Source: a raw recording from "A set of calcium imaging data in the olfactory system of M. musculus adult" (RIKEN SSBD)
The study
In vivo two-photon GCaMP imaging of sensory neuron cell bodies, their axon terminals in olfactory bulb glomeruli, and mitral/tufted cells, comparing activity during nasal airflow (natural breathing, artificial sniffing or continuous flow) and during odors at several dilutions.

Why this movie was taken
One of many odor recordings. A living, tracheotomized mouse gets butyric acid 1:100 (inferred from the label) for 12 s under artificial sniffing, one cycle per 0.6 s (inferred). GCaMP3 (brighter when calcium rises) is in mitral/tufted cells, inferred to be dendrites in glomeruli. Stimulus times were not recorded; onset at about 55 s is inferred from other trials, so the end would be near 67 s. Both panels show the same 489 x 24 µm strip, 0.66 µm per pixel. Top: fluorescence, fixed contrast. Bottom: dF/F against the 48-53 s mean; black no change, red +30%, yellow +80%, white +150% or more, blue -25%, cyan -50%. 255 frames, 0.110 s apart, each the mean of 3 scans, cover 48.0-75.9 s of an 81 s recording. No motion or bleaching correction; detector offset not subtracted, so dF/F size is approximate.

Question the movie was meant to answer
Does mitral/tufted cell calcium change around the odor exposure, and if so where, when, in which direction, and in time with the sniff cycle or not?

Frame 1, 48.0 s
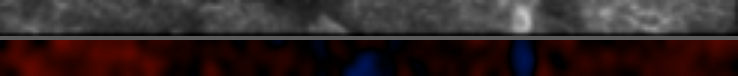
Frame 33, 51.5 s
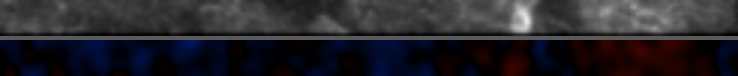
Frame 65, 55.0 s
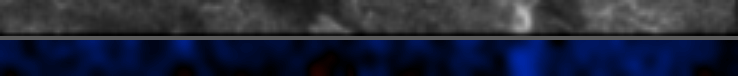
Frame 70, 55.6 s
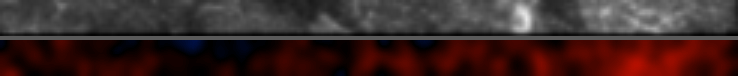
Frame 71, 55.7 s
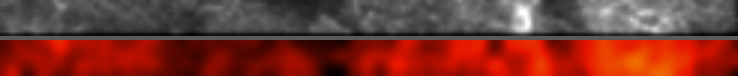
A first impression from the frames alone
Depth of post-odor suppression follows pre-odor airflow drive better than odor response size. Seen, from measurements in the notes: the end patch and cell body have the strongest pre-odor sniff swings and end lowest (about 25% and 35% below). The inner part of the opposite half swings least and falls only about 9%, although its odor rise (45-50%) resembles that of the middle patch, which falls about 16%. Inference: the undershoot may be the loss of tonic airflow-driven activity already included in the baseline, so that odor reveals how much each glomerulus was driven by air. Few regions, defocus and the unsubtracted offset limit this.

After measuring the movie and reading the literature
Regions pulsing with air dim most after odor
In four repeats from one small field of a mouse's olfactory bulb, regions that pulsed most with plain-air sniffs before an odor also dimmed most after it, more consistently than the size of the first odor response predicted, but how far that response faded predicted it too and the cause was not tested.

The tests that would decide the cause could not be run: no movie with airflow stopped, no pressure trace and no other field was available. What follows is a correlation within one field, seen in four repeats.

Mitral and tufted cells receive input from clean air, partly through mechanosensation in receptor neurons (PMC7378796), so a baseline under artificial sniffing includes air-driven activity. The first reader suggested that the post-odor dip is the loss of that activity.

The observation holds. Across 30 bins, pre-odor swing predicted the dip in 4 of 4 repeats (rho 0.57-0.80 gray, 0.69-0.88 decoded dF/F). It beat peak odor response in 4 of 4, barely in _5. The inner left patch is the clearest case: little swing, little dip, large odor response. The relation survived cross-trial comparison, offset guesses and spatial shifting. Averaging and blur make bins dependent; with about seven neuropil patches rho is 0.68, p=0.09 in gray and 0.89 in dF/F, and including gap and cell bins it drops to 0.29 in gray. The cell body falls much further than its swing predicts.

The fading of the odor response during exposure is a second predictor. It is weaker than swing in 3 of 4 repeats and stronger in _5; swing still contributes after removing it in 4 of 4.

Evidence on mechanism is mixed. Swings were smaller after odor in every neuropil patch in 4 of 4 repeats, while the rhythm continued. Swing and brightness recovered together in 3 of 4, not in _3. Lost swing predicted the dip on the trial mean (0.81), but in the main movie it added almost nothing beyond starting swing in neuropil bins (0.01 and -0.19). Trial-to-trial variation in swing did not predict the dip. I infer, at about 0.45, adaptation acting on a baseline that contains sniff-driven activity. General adaptation, lasting inhibition and an unrecorded flow change remain possible.

The record reports none of this, and the source paper was not found. The nearest paper opened, PMC8059884, already proposes loss of excitatory drive as a cause of mitral/tufted suppression. PMC13116878 describes airflow-dependent basal differences between glomeruli, and PMC7198493 a shared cAMP route for airflow and odor. What I did not find is the relation between plain-air swing and post-odor dip. It is a modest, testable correlation from one field. The tests needed are airflow cessation without odor, nasal pressure recorded through odor-off, and receptor-terminal imaging across many fields.

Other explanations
1. General adaptation or post-excitation silencing, with swing marking responsiveness rather than air drive (about 0.3). For: fading predicts the dip in 4 of 4 (0.24-0.84) and beats swing in _5. Against: swing remains after removing fading in 4 of 4.
2. Lateral or feedback inhibition outlasting odor (about 0.1). Not separable here; PMC8059884 argues MT suppression usually accompanies reduced glutamate.
3. Optical dilution by non-responsive fluorescence (about 0.07). Against: the inner left patch has small swing and dip but a large odor response; offset sweep. It may contribute within patches: without that patch the gray rhos are swing 0.73, fading 0.81, peak 0.19.
4. Flow or valve change at odor-off (about 0.05). Would scale with air drive. There are no flow traces. Against: swing loss differs between patches, and the end patch is already below baseline at 66 s. Not excluded.
5. Motion, focus or bleaching (about 0.03). Against: small lateral shifts, rapid fall with partial recovery, repeat in 4 of 4. Axial focus was not measured, and the cell body changes shape.

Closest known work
Nearest: PMC8059884 (opened in passages). Same: MT suppression accompanies glutamate falling below baseline, and loss of excitatory drive by sensory adaptation is proposed. Different: suppressive odor responses, with no plain-air sniff amplitude as predictor in the passages read. Left as new: only the across-region relation between plain-air swing and post-odor dip.
PMC13116878 (opened in passages; abstract): glomerulus-specific basal activity, partly airflow-driven, with long odor on/off. No sniff-swing vs dip relation in passages read.
PMC4585128 (opened in passages): prolonged odor reduces later glomerular responses; its abstract and title attribute this to reduced peripheral input. Tests odor responses, not air drive.
PMC8474650 (opened in passages): MT output adaptation; most glomeruli return to baseline, which differs from here.
PMC7198493 (opened in passages): mechanical and odor stimuli share the cAMP pathway in receptor neurons; single cells and OMP knockouts.
PMC7378796 and PMC6597857, opened in passages: sniff-locked and clean-air responses; no link to post-odor dip in passages read.
PMC3610170 and PMC4672005, opened in passages: sniff-driven or adapting MTC responses; nothing on this relation.

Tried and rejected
Rejected as sole causes:
- Offset or display scaling: offset sweep and independent decode keep the swing relation. Averaging 3 scans and the 4-um blur attenuate swings equally at a given frequency, give about 5.5 samples per cycle, and make neighbouring bins dependent; they inflate apparent n but should not create the spatial order (inference). The excerpt ends at 75.9 s, before recovery is complete, and the strip shows one plane.
- Shared noisy baseline: cross-trial test.
- Brightness: F0 rho 0.43; swing partial after F0 and peak 0.82.
- Broad-band noise: control band 0.05.
- One patch drives all: leave-one-patch-out swing 0.63-0.88, though the contrast with peak shrinks to 0.63 vs 0.32 without the low-swing patch.
- Payback for total odor response: rho -0.36.
Failed predictions of my reading: trial-by-bin covariation -0.18; joint recovery in _3; lost swing beyond starting swing in the main movie.

